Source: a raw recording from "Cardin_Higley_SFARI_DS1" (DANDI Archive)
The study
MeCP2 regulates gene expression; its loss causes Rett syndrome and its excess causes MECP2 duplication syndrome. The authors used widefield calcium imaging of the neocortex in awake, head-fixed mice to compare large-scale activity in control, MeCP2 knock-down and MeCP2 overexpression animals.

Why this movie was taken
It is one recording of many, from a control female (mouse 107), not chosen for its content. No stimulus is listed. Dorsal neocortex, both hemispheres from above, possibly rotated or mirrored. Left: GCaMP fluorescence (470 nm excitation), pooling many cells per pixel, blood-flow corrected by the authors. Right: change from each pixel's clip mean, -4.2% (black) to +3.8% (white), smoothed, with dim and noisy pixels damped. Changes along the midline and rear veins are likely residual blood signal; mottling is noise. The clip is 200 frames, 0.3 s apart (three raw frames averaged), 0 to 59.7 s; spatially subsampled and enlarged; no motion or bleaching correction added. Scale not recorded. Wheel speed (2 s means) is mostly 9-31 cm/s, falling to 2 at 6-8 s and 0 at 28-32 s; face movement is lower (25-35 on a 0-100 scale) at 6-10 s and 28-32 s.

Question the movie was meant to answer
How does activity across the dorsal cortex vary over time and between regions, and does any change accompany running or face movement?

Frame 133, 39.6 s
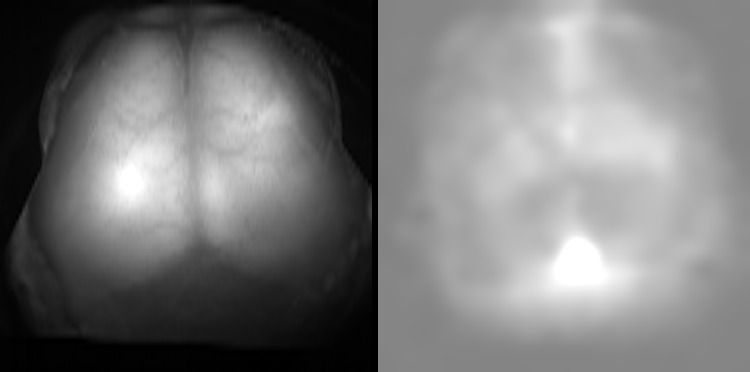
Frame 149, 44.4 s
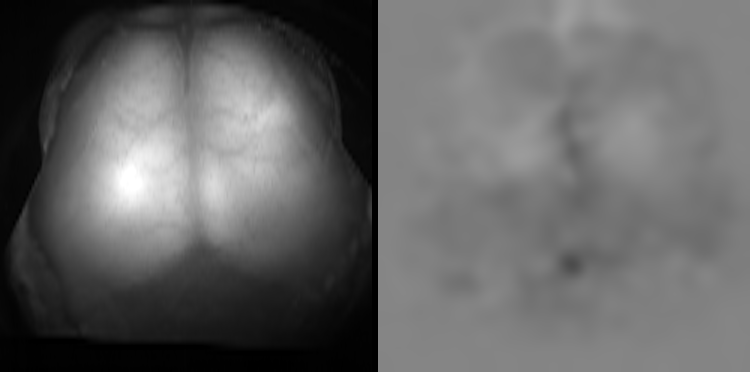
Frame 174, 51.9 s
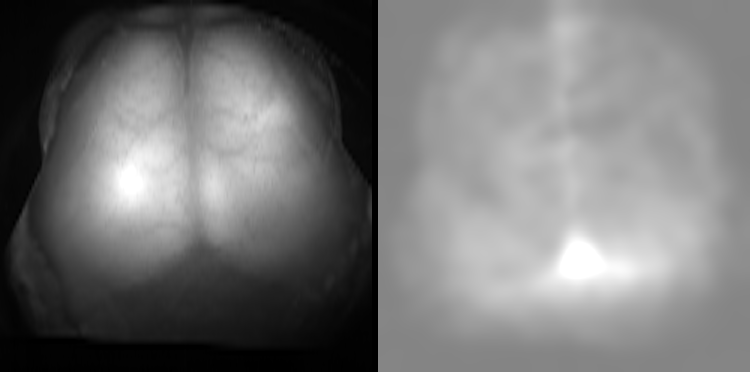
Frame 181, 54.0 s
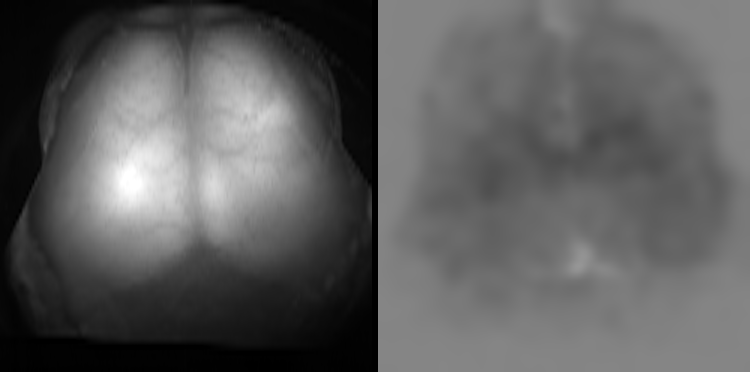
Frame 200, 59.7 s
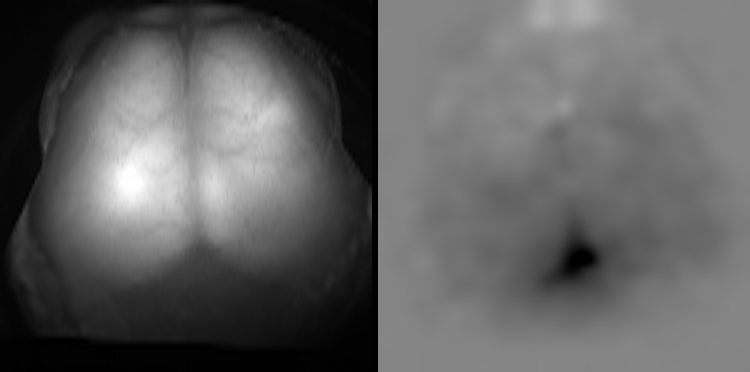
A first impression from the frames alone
A single mirrored multi-focus burst with delayed frontomedial recruitment, without parallel in the rest of the clip. Seen: four compact foci, nearly mirror-symmetric, stand out by 52.5 s and persist at 52.8 s, when a broad frontomedial area is also high; all fade by 53.4 s. The neuron-free rear junction is low or near average, so venous spread cannot draw this pattern. Known: sensory events recruit connected sensory and frontal motor areas through thalamus, callosum and long-range axons. Inference: the foci may be a coactivated network, such as whisker, auditory or higher visual and parietal fields plus secondary motor cortex, triggered by a sound, whisk, startle or postural jolt, or arising spontaneously. No stimulus is listed, and the layout differs from every earlier focus.

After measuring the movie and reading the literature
Brief mirrored four-spot flash across mouse cortex
For about half a second in one minute of recording, two matching pairs of spots at the side and towards the back of a mouse's cortex lit up together; one of five other recordings shows a similar but not identical event, and what set it off is unknown, though an ordinary response to a sound or a movement is likely.

The four-spot burst is real, but its cause cannot be decided. The reference channel, raw 10 Hz frames, an atlas and sound, whisker or paw records were not available, so every statement about areas or trigger is inference.

Seen: in 1 event in 200 frames, two lateral and two more medial posterior foci stand out together in frames 176 and 177 and fade in 178. The weakest of the four reaches z 3.6, against about 1.2 in any other frame. Frame 177 also has the largest residual from the clip's other patterns, though 176 ranks fifth. Mirror symmetry by itself is ordinary here; it is the layout that is rare. Measured motion is at most 0.025 display pixels, and the rear vein is strongly negative as the foci appear. Averaging and interpolation could not create four separate foci, but smoothing and edge damping affect their shape.

The frontomedial part peaks at 177, a frame after the foci stand out, and exceeds what the anterior midline predicts, but only near the midline. I rate it about even between cortex and vessel. A one-frame delay in one event does not establish a sequence.

Recurrence is limited. At registered positions, 0 of 5 other movies repeat it. By eye, 1 of 5 does: in mouse 405 (MeCP2 overexpression) lateral spots appear at 118-119, and lateral plus medial spots at 126-127 and 133-135. This needs the medial regions moved inward and all regions forward, so it is a similar, not demonstrably identical, pattern. The same mouse's other clip has only a broad partial match. Nothing can be said about genotype, and 'without parallel' applies only to this minute of a roughly 46-minute recording.

From rough vessel landmarks I infer lateral temporal, perhaps auditory, cortex and parietal or posterior somatosensory cortex. An unlogged sensory event, such as a sound, is my leading explanation at about 50%, ahead of a spontaneous burst or a movement alone. Wheel speed fell from 31 to 23 cm/s and face movement rose from 41 to 48 between the neighbouring 2 s bins; both lie in the usual range but do not exclude a twitch.

The nearest paper opened (PMC7142160) shows an auditory cue activating A1 with anterior-medial and hindlimb areas in example mice. What is left as new is one bilateral example with no listed stimulus. The record reports no such event and no paper for the dataset was found. This is a well-measured but ordinary case; full-length recordings with the reference channel would settle most of it.

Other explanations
1. Spontaneous network burst, no trigger (about 25%). For: no stimulus is listed. Against: nothing specific; not separable from an unlogged sound with these data.

2. Movement-linked burst without sound (about 20%). For: the mouse is running, face movement rises from 41 to 48 as the event starts, the medial foci could be trunk or limb cortex, and mouse 106 shows a different, more anterior medial pair at frame 147 (43.8 s), during its only running bout (40-46 s). Against: the strongest focus lies far lateral; wheel and face values are not unusual.

3. Residual blood signal, correction error or motion making the four foci (about 5%). For: blood-like midline and vein signals dominate the clip, and the reference channel was not available. Against: the vein has the opposite sign in 176, and measured shift is at most 0.025 px.

4. Judged separately: the frontomedial part is mainly midline vessel signal (about 50%). For: centred on the midline, ordinary flanks. Against: it exceeds its prediction from the anterior midline more than in any other frame. In mouse 405 two off-midline frontal spots rise in 133-137, but their z of about 2-3.4 is matched or exceeded elsewhere in that clip.

Could processing produce it? Averaging three raw frames, line subsampling and interpolation cannot place four separate foci, but 5 px smoothing sets their size, damping of dim pixels can trim the lateral ones near the edge, and 0.3 s sampling limits any delay to one frame. The clip is 600 of 27,390 raw frames, so 'single' applies only to this minute.

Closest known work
PMC7142160 (Gilad & Helmchen 2020; opened, passages read; nearest paper opened). Same: wide-field calcium imaging in mice; example maps show an auditory cue activating A1 and also anterior-medial and hindlimb areas, and with learning activity runs from auditory cortex to RL to barrel cortex. Different: trained mice and a known cue; the passages read do not describe a mirrored two-hemisphere pattern. Left as new: one unprompted, bilateral example in an untrained recording with no listed stimulus, and possible later medial frontal activity. That is a further case, not a new kind of response.

PMC9905016 (Bimbo et al. 2023; abstract only). Same: sounds evoke stereotyped activity outside auditory cortex, predicted by small body movements. Different: Neuropixels in visual cortex.

PMC5958066 (abstract only). Same: parietal neurons respond to auditory cues. Different: two-photon imaging of parietal cortex only.

PMC5401891 (abstract only). Same: a conserved repertoire of large-scale cortical patterns in mice. Different: voltage slow waves under anaesthesia and sedation.

Mohajerani et al. 2013 (spontaneous sensory-like motifs) was recalled as a lead; the id tried did not open, so it is untested.

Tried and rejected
- Phase correlation returned essentially zero shift in every frame and one attempt to change its settings failed; replaced by a gradient fit tested on imposed shifts.
- Template of frame 176 in other movies: 0.51 in the same mouse (frame 181, broad posterior rise); with small offsets 0.62 and 0.60 in mouse 405 (frames 119 and 133), but 0.53 in mouse 115 from broad posterior activity. The score alone is not specific.
- Mouse 405 regions placed after viewing: lowest z 2.98 at frame 134; 316 random layouts reached 2.13, but this comparison is post hoc and the fixed registered regions give at most 0.95 in that movie.
- Mouse 106 frame 147 reached 3.77 in the random-layout scan, above the main event's random-layout maximum of 3.11, so a high score does not by itself identify this pattern; by eye it is a more anterior medial pair with weak lateral spots. The other mouse 106 clip showed nothing similar.
- Mirror correlation was tested as a marker and rejected.

